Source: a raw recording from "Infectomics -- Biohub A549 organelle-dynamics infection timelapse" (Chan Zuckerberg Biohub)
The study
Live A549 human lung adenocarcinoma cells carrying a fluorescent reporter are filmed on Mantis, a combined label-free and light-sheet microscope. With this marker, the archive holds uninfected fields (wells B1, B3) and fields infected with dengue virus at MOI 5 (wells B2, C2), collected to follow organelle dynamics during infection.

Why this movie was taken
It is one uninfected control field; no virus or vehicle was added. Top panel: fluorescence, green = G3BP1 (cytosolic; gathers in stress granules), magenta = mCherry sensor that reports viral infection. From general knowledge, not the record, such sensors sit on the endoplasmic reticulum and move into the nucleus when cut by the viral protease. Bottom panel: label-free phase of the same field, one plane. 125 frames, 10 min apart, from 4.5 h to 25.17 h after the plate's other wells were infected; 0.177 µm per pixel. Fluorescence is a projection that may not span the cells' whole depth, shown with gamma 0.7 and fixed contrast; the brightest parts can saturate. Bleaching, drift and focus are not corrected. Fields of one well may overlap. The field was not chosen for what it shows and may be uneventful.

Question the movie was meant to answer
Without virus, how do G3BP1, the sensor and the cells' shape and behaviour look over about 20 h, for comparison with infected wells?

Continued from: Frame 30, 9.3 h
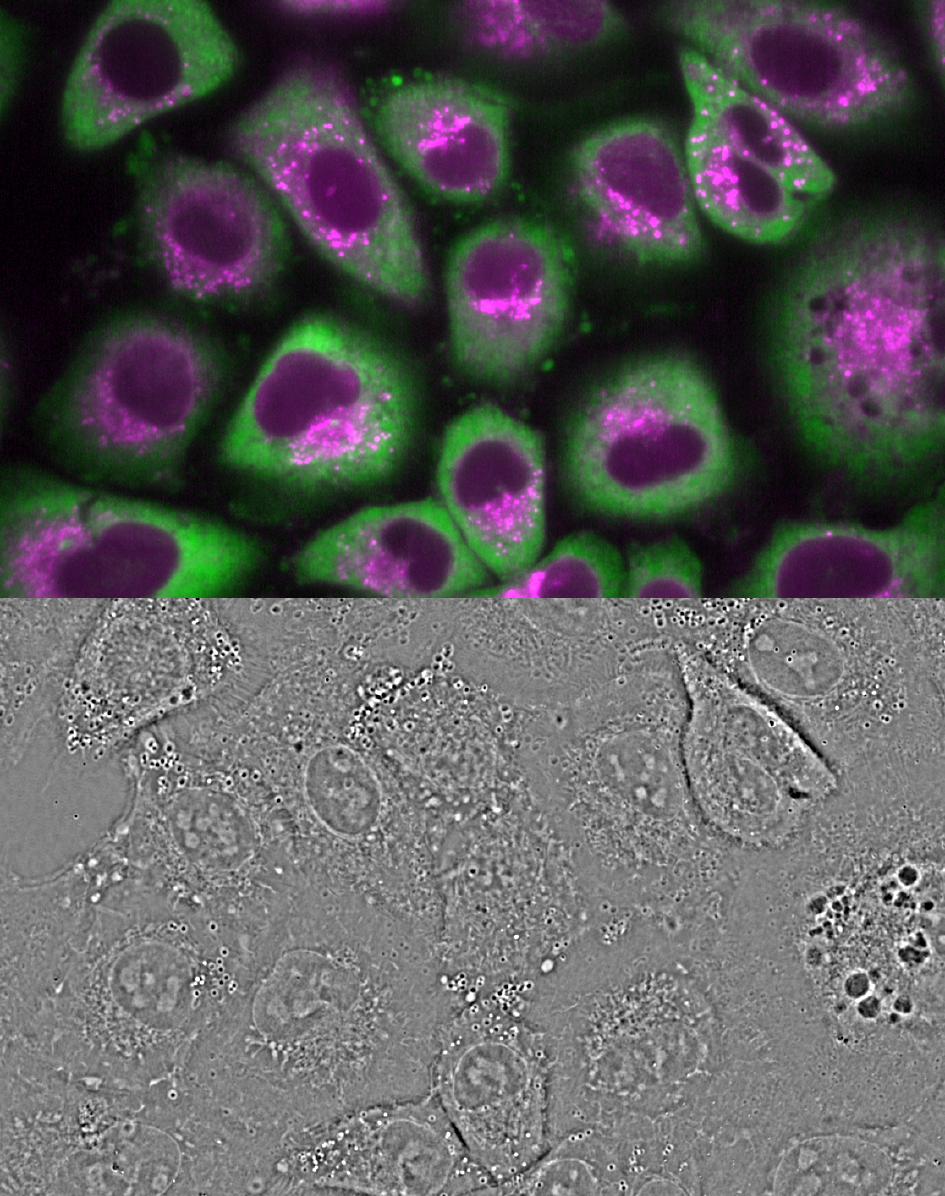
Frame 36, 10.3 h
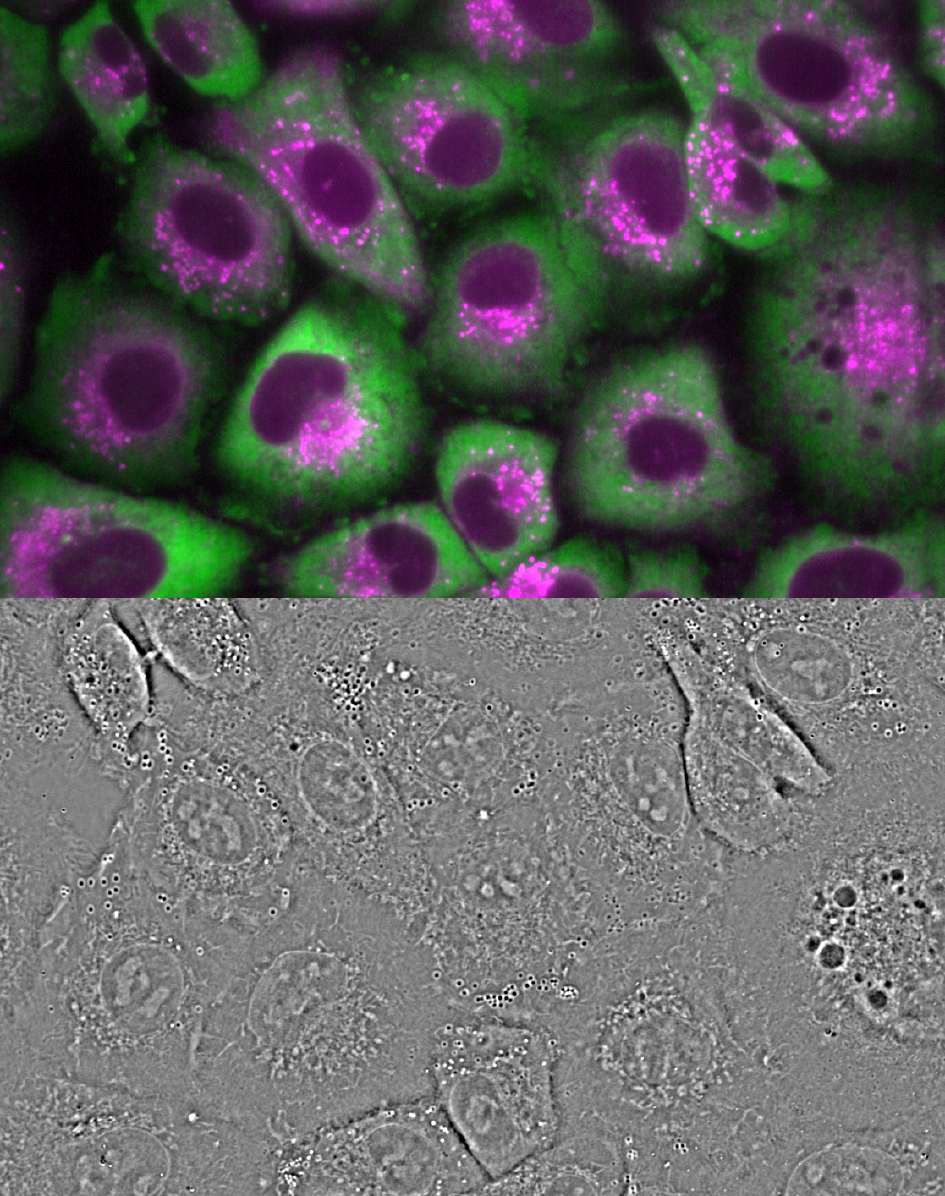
The retracting cell beside the open substrate enters mitosis and divides within this interval. By 9.5 h it has rounded into a tense sphere without a distinct nucleus. A plate-like chromosome band lies across it at 9.7 h, a furrow splits it at 9.8 h, and two daughters have separated by 10.0 h. They flatten by 10.3 h, with nuclei again excluding G3BP1. A thin link with a small refractile knot joins them, probably a midbody bridge awaiting abscission.

Neighbours advance over the open substrate, which shrinks from about 400 to 270 µm² during this hour.

The central daughters born near 9 h now show distinct nucleoli, so they are probably resuming ribosome production in early G1. They are still two bodies: a cleft holding about a third of the G3BP1 signal at its margins lies between their nuclei, and a refractile knot within it is probably their own midbody, so cytokinesis may not be finished.

Vacuoles persist in the large cell. G3BP1 forms no clear granules even through this division, and diffuse nuclear sensor stays at baseline.

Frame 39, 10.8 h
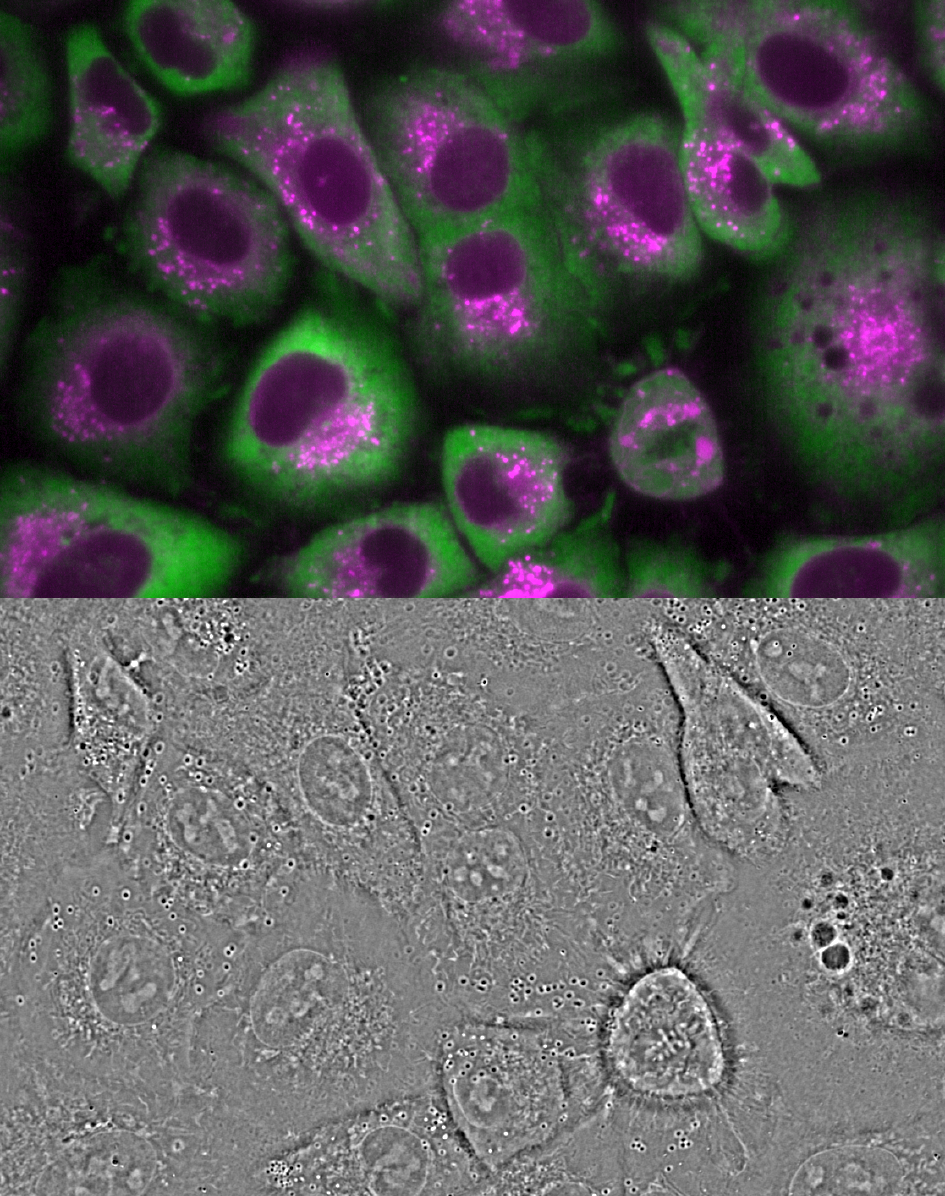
A further cell, the one whose nucleus was notched around its puncta, enters mitosis between the central daughters and the vacuolated cell. Its nucleus is still intact at 10.5 h. By 10.7 h G3BP1 and sensor blur into the nuclear space, so the envelope has broken down, and one flank is retracting. By 10.8 h it is a compact body ringed by retraction fibres. Its chromosomes form separate short bars near the centre rather than a clean plate, suggesting prometaphase. Sensor condenses into coarse peripheral patches around a sensor-poor centre that keeps G3BP1, probably membranes excluded by the spindle. These patches are not stress granules, because G3BP1 stays diffuse.

The central sisters appear to merge. Their nuclei approach from about 23 to 17 µm apart, and the G3BP1-poor cleft between them fills until, at 10.8 h, the cytoplasm there is as bright as at the cleft's former margins. Furrow regression into one binucleate cell is the likeliest reading, though thin overlapping margins could look similar.

The newest pair spreads, its refractile knot persisting, so abscission may be incomplete. With its neighbours it covers nearly all the remaining open substrate, about 20 µm² by 10.8 h. Vacuoles remain, and interphase nuclei keep baseline sensor.

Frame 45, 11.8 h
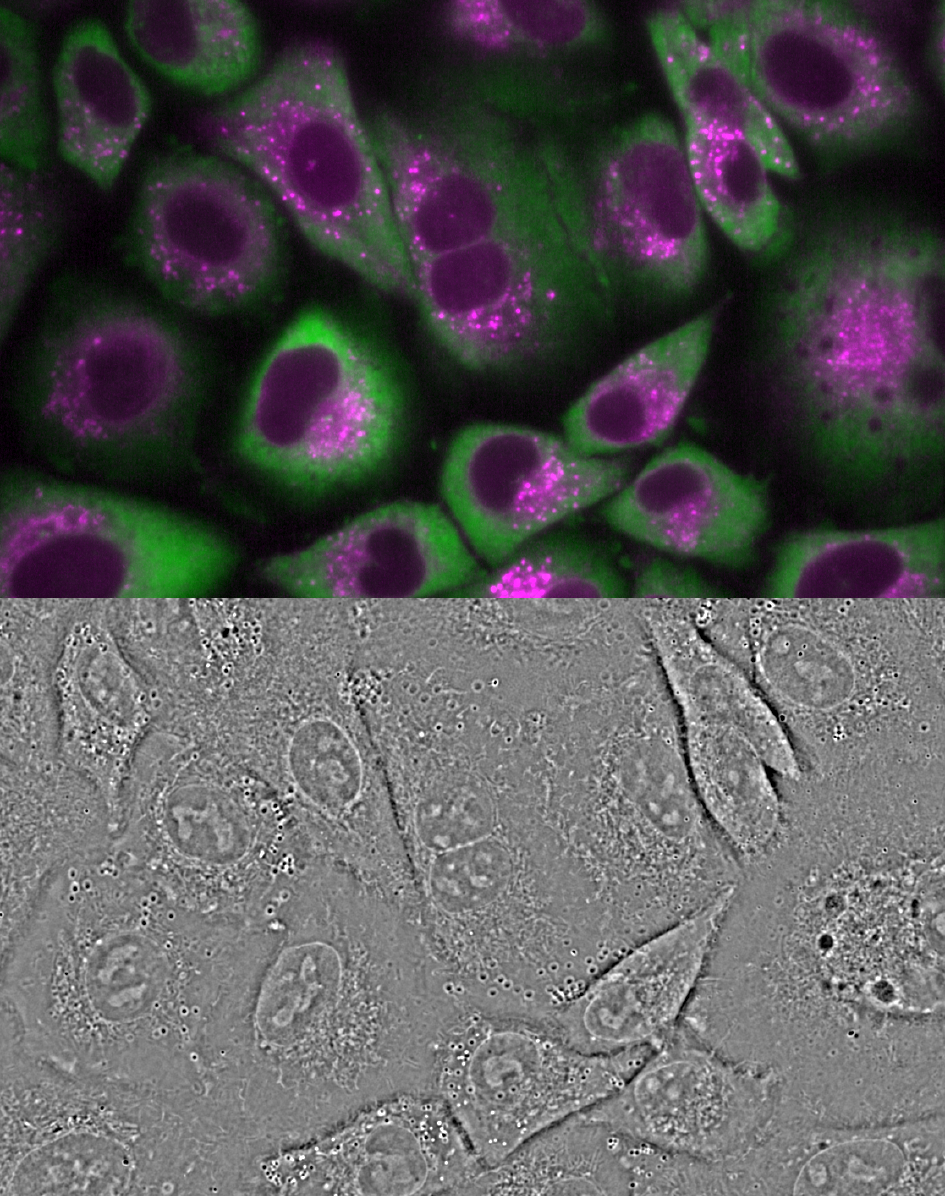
The cell that was in prometaphase completes division. It stays rounded at 11.0 h, then at 11.2 h it is already waisted and putting out ragged lobes before separation is clear, so re-adhesion begins during furrowing. Its midzone again holds G3BP1 but little sensor. By 11.3 h two daughters have small nuclei, with puncta on the sides facing away from the sister. This repeats the mirrored arrangement of the central pair and fits inheritance near opposite spindle poles. The nuclei then enlarge as import presumably resumes, and the lower one's lobed outline smooths by 11.8 h. A neighbour extends a tip into the vacated space.

The central sisters' nuclei meet by about 11.3 h and flatten together, with G3BP1 continuous around both and no cleft left. This strengthens furrow regression and a binucleate cell, though a thin border could be hidden.

The tapering cell beside them carries a small, irregular sensor focus inside its nucleus, about three times brighter than its nucleoplasm. This could be a reporter aggregate or a membrane infolding; diffuse nuclear sensor does not rise.

The large cell's vacuoles enlarge until about 11.2 h, then shrink unevenly. G3BP1 still forms no clear granules.

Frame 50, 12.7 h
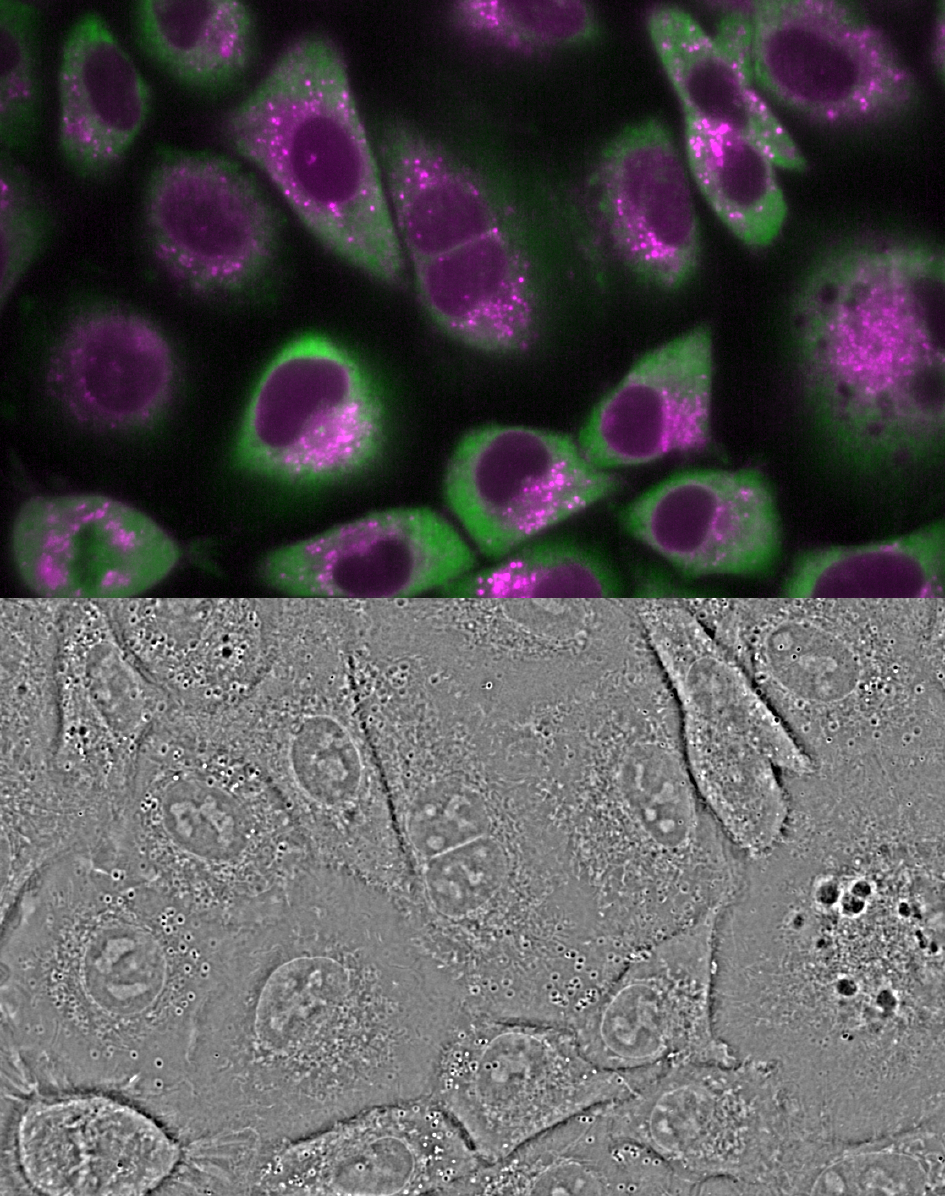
The large cell at the lower left of the sheet enters mitosis and reaches metaphase in about 20 minutes. Its nucleus is intact at 12.3 h. By 12.5 h G3BP1 and sensor mix through the nuclear space, so the envelope has broken down, and by 12.7 h the cell has contracted to a compact body anchored by retraction fibres. A G3BP1-poor bar, matched by an irregular band in phase, now crosses it and is probably the chromosome plate. Coarse sensor patches frame a sensor-poor centre around this bar, as in the last mitosis, which again suggests a spindle excluding membranes.

The pair born near 11.2 h spreads: the upper daughter broadens and its edge flattens, and nucleoli sharpen. The lower one's puncta move from below its nucleus to its flank, so mirrored clusters prove transient.

The central nuclei stay pressed together. The bright seam between them ends at the nuclear margins, which fits a thin cytoplasmic slit and favours one binucleate cell, without proving it.

Vacuoles swell again in the large cell. G3BP1 forms no clear granules; its narrower outlines in flat cells probably reflect depth, since phase shows no matching retraction.

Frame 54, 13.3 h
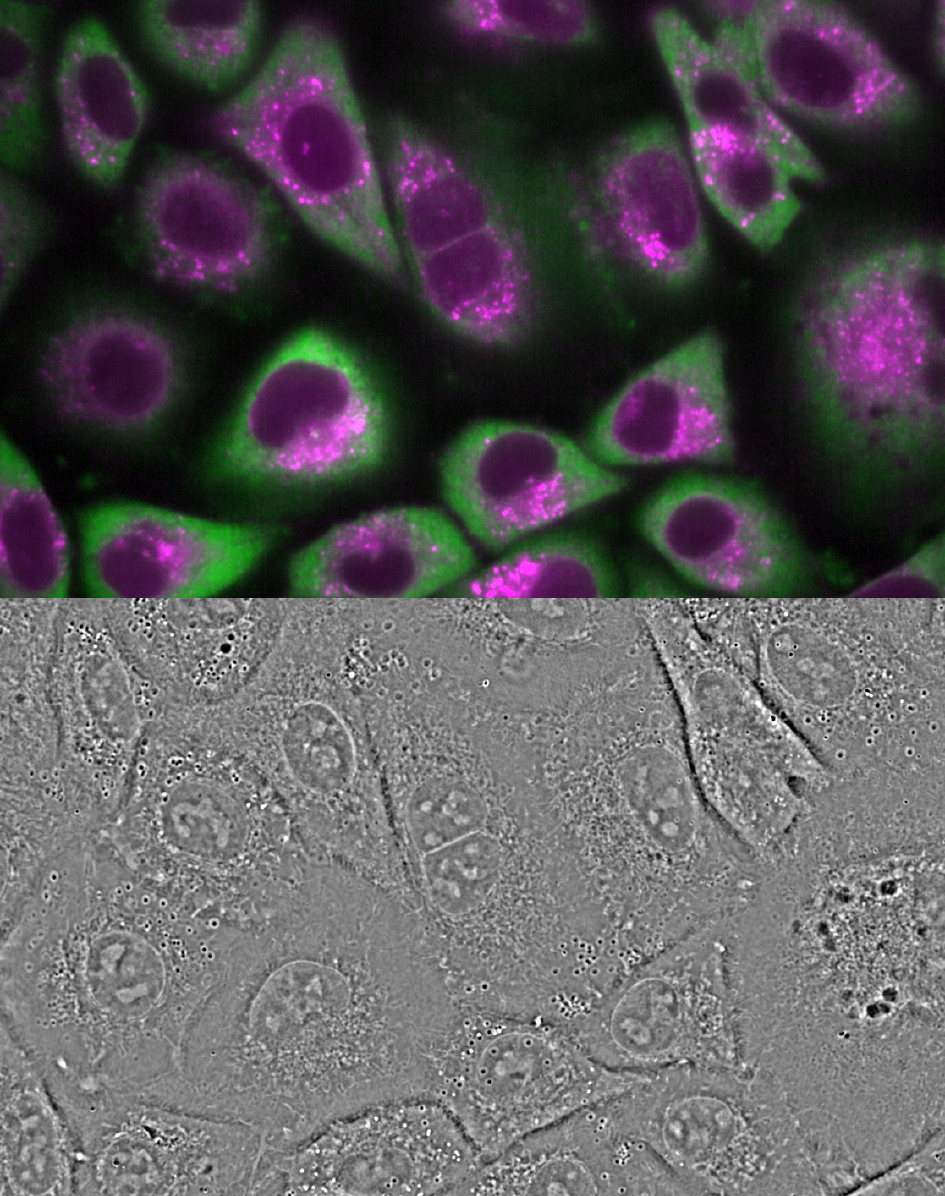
The lower-left mitotic cell passes from metaphase to two separated, rounded daughters within ten minutes, by 12.8 h. The right one holds a G3BP1-poor crescent of probable chromatin framed by sensor puncta and already pushes out ragged lobes, so adhesion again returns early. By 13.0 h both are flattening, with small lobed nuclei that exclude G3BP1 and puncta mainly on the sides away from the sister. The nuclei then enlarge and smooth by 13.3 h, probably as membrane seals and import resumes, and a refractile knot left between the sisters is probably their midbody. This third mirrored arrangement strengthens the spindle-pole inheritance idea.

The large cell's vacuoles swell into a few big compartments until about 13.0 h, then become lobed and shrink. Their holes in both fluorescent signals mostly fade too, suggesting repeated filling and emptying, though depth may contribute.

The central nuclei remain pressed together. G3BP1 forms no clear granules, and no interphase nucleus clearly gains diffuse sensor.

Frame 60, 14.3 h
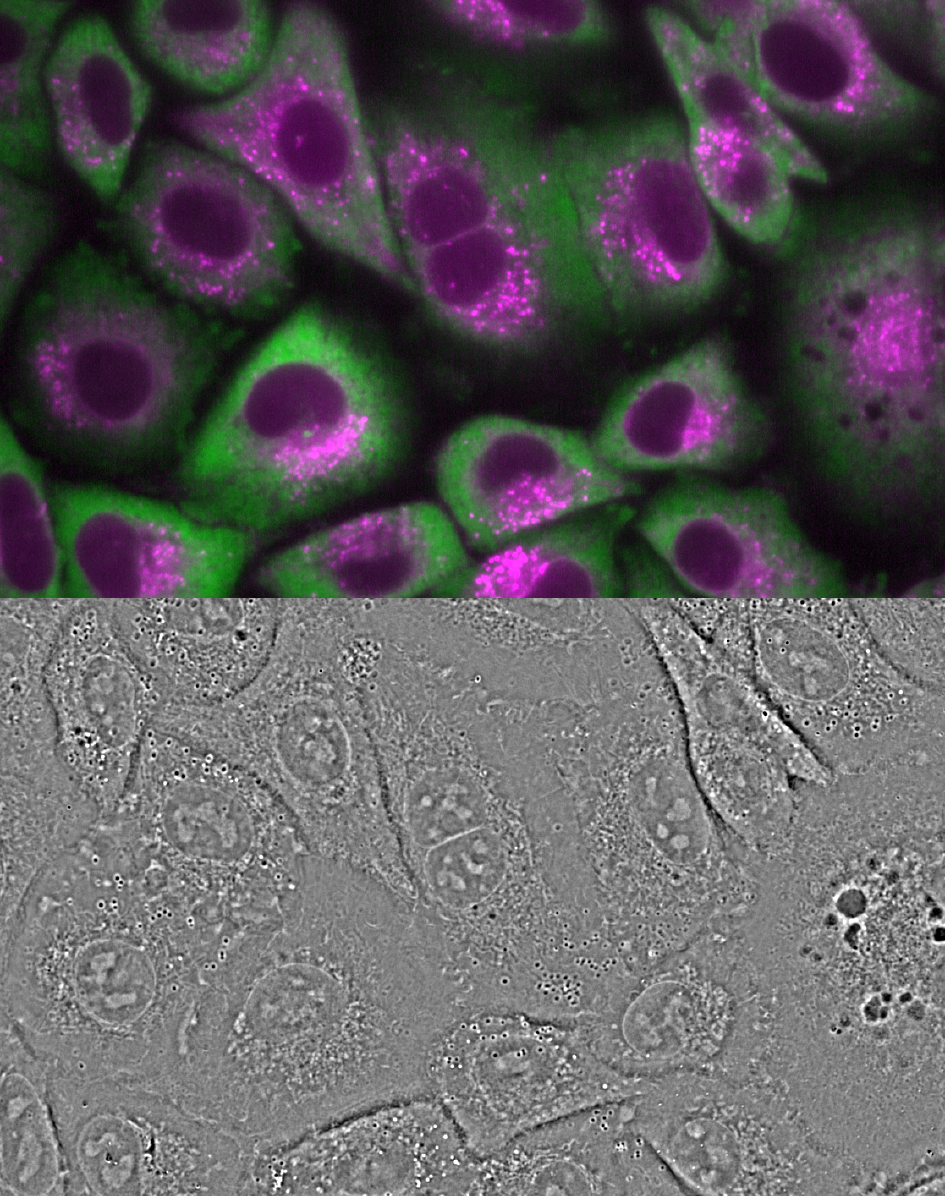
No cell enters mitosis this hour; the sheet is mostly settling after its divisions, while the large cell refills its vacuoles. Its compartments grow unevenly from about 13.8 h, and by 14.3 h one large, round, tense vacuole stands among smaller ones, with matching gaps in G3BP1 and sensor. This further filling phase supports a recurring cycle of fusion, water influx and emptying, probably endolysosomal or macropinocytic.

The central nuclei stay flattened together. When flat cytoplasm is in view, a dark gap separates this cell from its right-hand neighbour, whereas the seam between the nuclei stays bright. That contrast strengthens the case for one binucleate cell.

Beside the vacuolated cell, an angular cell flattens: its refractile edges fade and its puncta tighten beside the nucleus. The lower cell of the compact upper-right pair withdraws a pointed tip and rounds its end, but its nucleus remains intact.

G3BP1's apparent width flickers between frames, reflecting depth rather than spreading. No clear granules form. Diffuse nuclear sensor stays at baseline, but the tapering cell keeps its single intranuclear sensor focus, now roughly four times its nucleoplasm.

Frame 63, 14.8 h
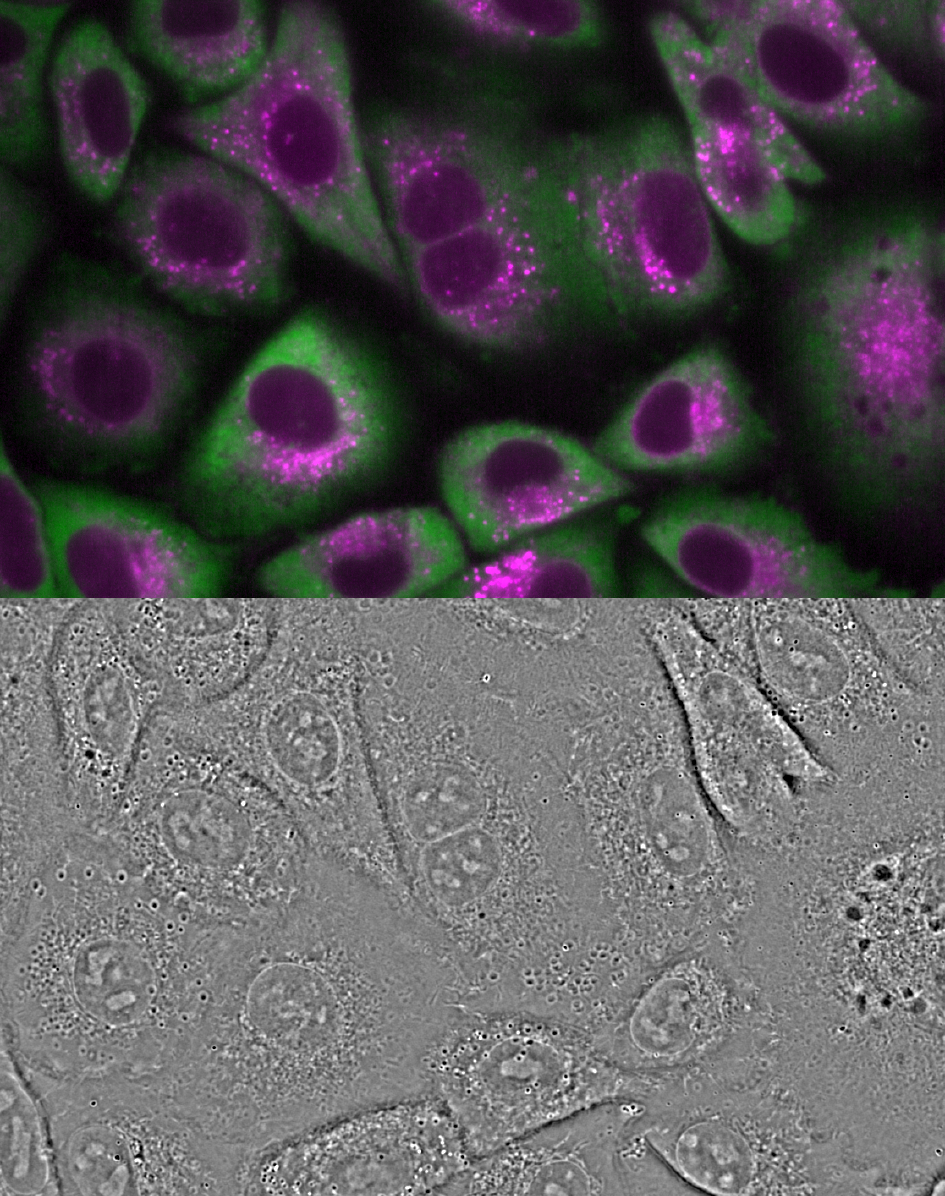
The large cell's filling phase gives way to another emptying or breakup phase. Its big round vacuole is gone by 14.5 h, leaving several smaller compartments that are less swollen and more irregular by 14.8 h. Fission and water export would both explain this and fit the recurring cycle proposed earlier, though fainter gaps in the two fluorescent signals may partly reflect depth.

In the strongly G3BP1-positive cell at the sheet's centre-left, the nucleus loses its lower indentation and becomes a tilted oval, while its puncta loosen from a compact pad into an arc. The organelle cluster may be pressing less on the nucleus, but rotation could also hide the notch. In the probable binucleate cell, puncta spread more loosely along the flank as the nuclei stay pressed together.

The lower cell of the compact upper-right pair has a less distinct nucleus, with puncta now overlying its upper part; overlap, depth or early mitosis could explain this. No cell rounds up, no clear G3BP1 granules form, and nuclear sensor remains at baseline elsewhere.

